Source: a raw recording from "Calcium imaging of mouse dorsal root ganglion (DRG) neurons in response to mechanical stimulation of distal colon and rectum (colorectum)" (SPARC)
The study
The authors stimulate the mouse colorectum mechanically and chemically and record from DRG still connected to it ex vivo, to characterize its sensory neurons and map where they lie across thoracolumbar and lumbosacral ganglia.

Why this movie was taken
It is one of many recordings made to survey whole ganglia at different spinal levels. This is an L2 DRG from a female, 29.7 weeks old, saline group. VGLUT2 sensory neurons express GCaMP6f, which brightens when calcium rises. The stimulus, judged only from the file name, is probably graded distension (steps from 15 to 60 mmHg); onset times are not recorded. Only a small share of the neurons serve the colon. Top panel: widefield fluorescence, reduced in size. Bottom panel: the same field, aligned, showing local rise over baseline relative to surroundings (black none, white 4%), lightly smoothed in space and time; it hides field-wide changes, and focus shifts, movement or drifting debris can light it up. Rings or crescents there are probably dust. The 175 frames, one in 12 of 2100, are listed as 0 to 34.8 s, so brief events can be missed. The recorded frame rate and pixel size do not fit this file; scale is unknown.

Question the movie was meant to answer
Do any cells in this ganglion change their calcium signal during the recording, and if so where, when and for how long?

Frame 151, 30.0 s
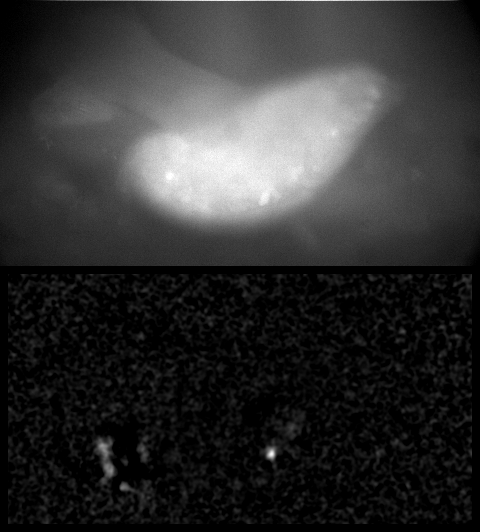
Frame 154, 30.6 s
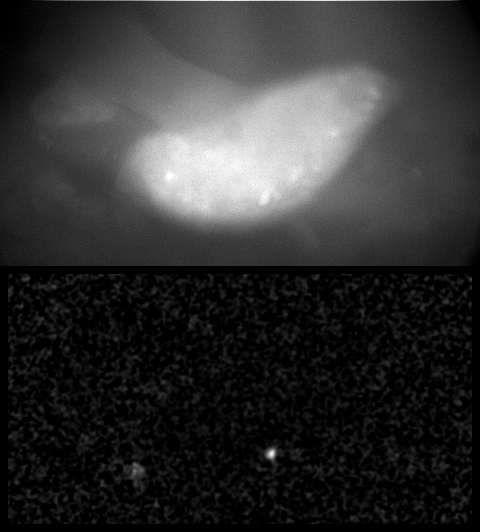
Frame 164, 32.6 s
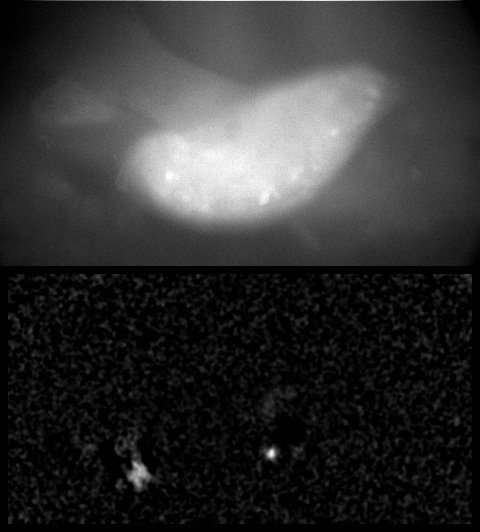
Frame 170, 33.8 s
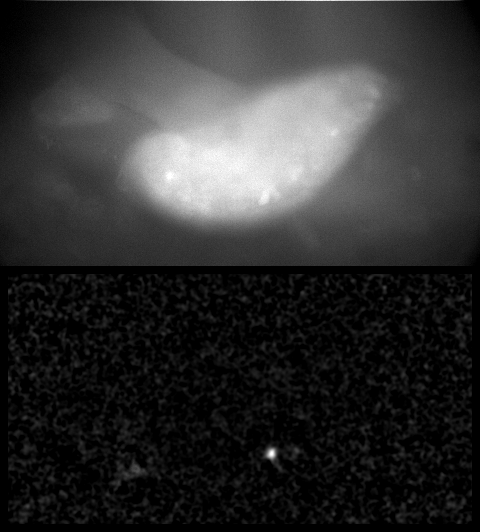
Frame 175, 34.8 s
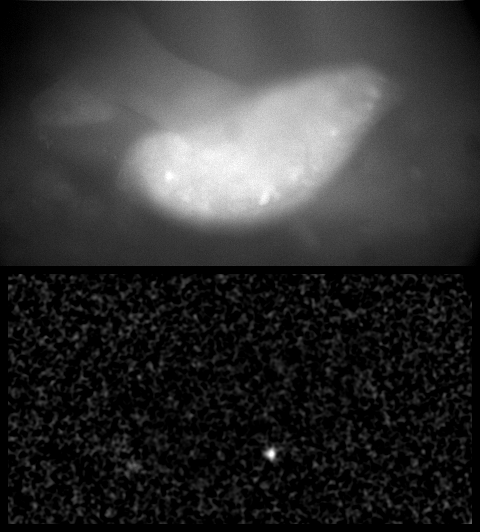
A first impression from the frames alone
Calcium stays at a plateau for nearly four seconds after the presumed release, with no visible decay. Seen: the ganglion moves back at about 31.0 s, yet the spot is as bright at 34.8 s as at 31.8 s. It also dimmed at the third presumed release, so its behaviour changes between steps. Established: GCaMP6f in DRG somata usually recovers within 1 to 2 s (PMC6513768), so a flat plateau is longer than passive recovery predicts. Inference: possible causes are afterdischarge, sustained wall tension or contraction after release, ongoing firing unrelated to pressure, slow calcium clearance, or release from stores. The recording ends before recovery.

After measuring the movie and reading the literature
One sensory neuron stays bright after presumed release
One nerve cell in a mouse sensory ganglion lights up late in a bowel-stretch recording and stays bright for the last 3.8 seconds after the tissue moves back; continued firing is the likeliest reason, but neither the firing nor its cause was measured.

One spot on the convex margin of this L2 ganglion brightens late and does not recover before the movie ends. That is one cell, in one trial, for 3.8 s. Its cause could not be tested: there is no pressure log, spike recording, long-train control or later footage.

The rise map used by the first reader is smoothed and partly clipped, so it could not prove a plateau. The fluorescence panel, unclipped here, does. After alignment and removal of local gradients, the spot climbs during the fourth displacement epoch, reaches about 8% of local brightness by 30 s, and stands at about 9% over the final two seconds, with a slightly upward trend of 0.31 +- 0.11 % per second. None of 271 control positions exceeded 0.7%.

The ganglion's displacement shows four 5-s epochs that match the four 5-s pressure steps in the source Methods, so 31.0 s is plausibly the end of 60 mmHg. This is inferred. The tissue does not return to its starting position and drifts again, so the wall may still have been loaded or contracting.

Simple clearance fits poorly but is not excluded. This cell's smaller rises fell with time constants of about 0.4 to 1.5 s, and cells in two other movies gave 0.57 to 0.83 s. Against my reading, a T13 cell fell more slowly after its largest rise, at 2.96 s. Even that, or 5 s, predicts 2 to 4% remaining rather than 9%. The authors report 1.31 s transients and 1-2 s recovery, both for spike-evoked transients. With slower GCaMP6s, trains above 50 spikes can leave a plateau in DRG neurons, the nearest published precedent. Continued calcium entry, most simply unresolved ongoing firing, remains the best explanation at about 60%.

A link to pressure is weak. The signal first appears near the second return, wanders within the third step, and fell just before the third return. In the second run of this ganglion the same site stayed flat, perhaps because of focal plane. No opened movie (0 of 5) shows the same plateau, but none of the three cells I could score elsewhere was elevated at its last release, so the absence says little. Two of those three showed new calcium rises after that release, so activity then is not special.

The source passages read do not report this; Figure 6 could not be viewed. Sustained firing and plateaus after long trains are known. What is left is one sound but unexplained example. The full 2100-frame trace and valve log would be the first checks.

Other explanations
Slow calcium clearance after a long train (about 22%): PMC6709205 reports a plateau during decay after >50 action potentials with GCaMP6s, and the T13 20200320 cell fell with tau 2.96 s after its 9% rise, slower than after small rises, so small-transient constants may not extrapolate. Against: tau 2.96 s would leave about 2.2% and tau 5 s 3.7%, while the signal rises. Store release or mitochondrial recycling belongs here; not excluded.
Calcium overload or injury of a stressed neuron in a tugged explant (about 11%): fits a one-way rise; untestable because the movie ends.
Focus or movement (about 4%): slow x drift from 26 to 31 s coincides with the rise, and whole-ganglion sharpness fell by about 9%. Against: most of the sharpness loss came before 18 s, local shift is <=0.02 px, there is no jump at 31.0 s, null positions stay below 0.7%, and the neighbouring bright body shows no such rise in the difference image.
Indicator saturation hiding a fall (about 2%): the background dilution leaves true amplitude unknown.
Display processing (about 1%): the derived panel is smoothed and clipped and could have faked flatness, but the plateau is present in the unclipped fluorescence panel. Keeping single frames (1 in 12) can hide spikes but is unlikely to create a sustained rise; the file's end truncates the decay.

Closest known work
Nearest, opened: PMC6709205, mouse DRG with GCaMP6s: trains of >50 action potentials give a plateau during the decay. Same: sensory soma with a plateau. Differs: slower indicator, parvalbumin neurons, electrical trains. What is left as new is only one visceral-preparation example after presumed distension.
PMC6513768 (opened): same group and steps; GCaMP6f 'usually returns to the baseline level within 1-2 sec'; above 4 Hz accumulated fluorescence is a proxy for firing rate. The first reader's citation is right, but it concerns spike-evoked transients, not recovery after a long train.
PMC7991386 (opened): source paper; transient duration, no persistence reported in passages read.
PMC11017743 (opened): in vivo mouse DRG GCaMP6s; ongoing firing hides the true calcium baseline until lidocaine; inflamed limb.
PMC3791392 (opened): rectal afferent endings discharge while stretch is maintained; not after release.
PMC6288476 (opened in part): review; muscular afferents respond to contraction, splanchnic mesenteric afferents often adapt rapidly.
PMC13254814 (opened): bladder afferents; no post-distension firing in the passages found.

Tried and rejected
Clipped bottom panel as the measure: rejected, re-measured in the top panel. Misalignment, local shift and gradient artefact: rejected by gradient regression and 271 null positions. Spike-like structure in the plateau: not found. L2 Lyr2 as a simultaneous second camera: displacement matches at a 2.2 s lag (y r=0.98, x r=0.79), which the shared step program could also give; the best search for bleed-through gave r=0.38 for the Lyr2 cell in this movie and 0.11 for this cell in Lyr2, so a separate run is favoured but undecided. Points at (72,123), (38,360) and (260,248), shared by the L5 and T13 movies within 1-2 px: rejected as dust or optics.

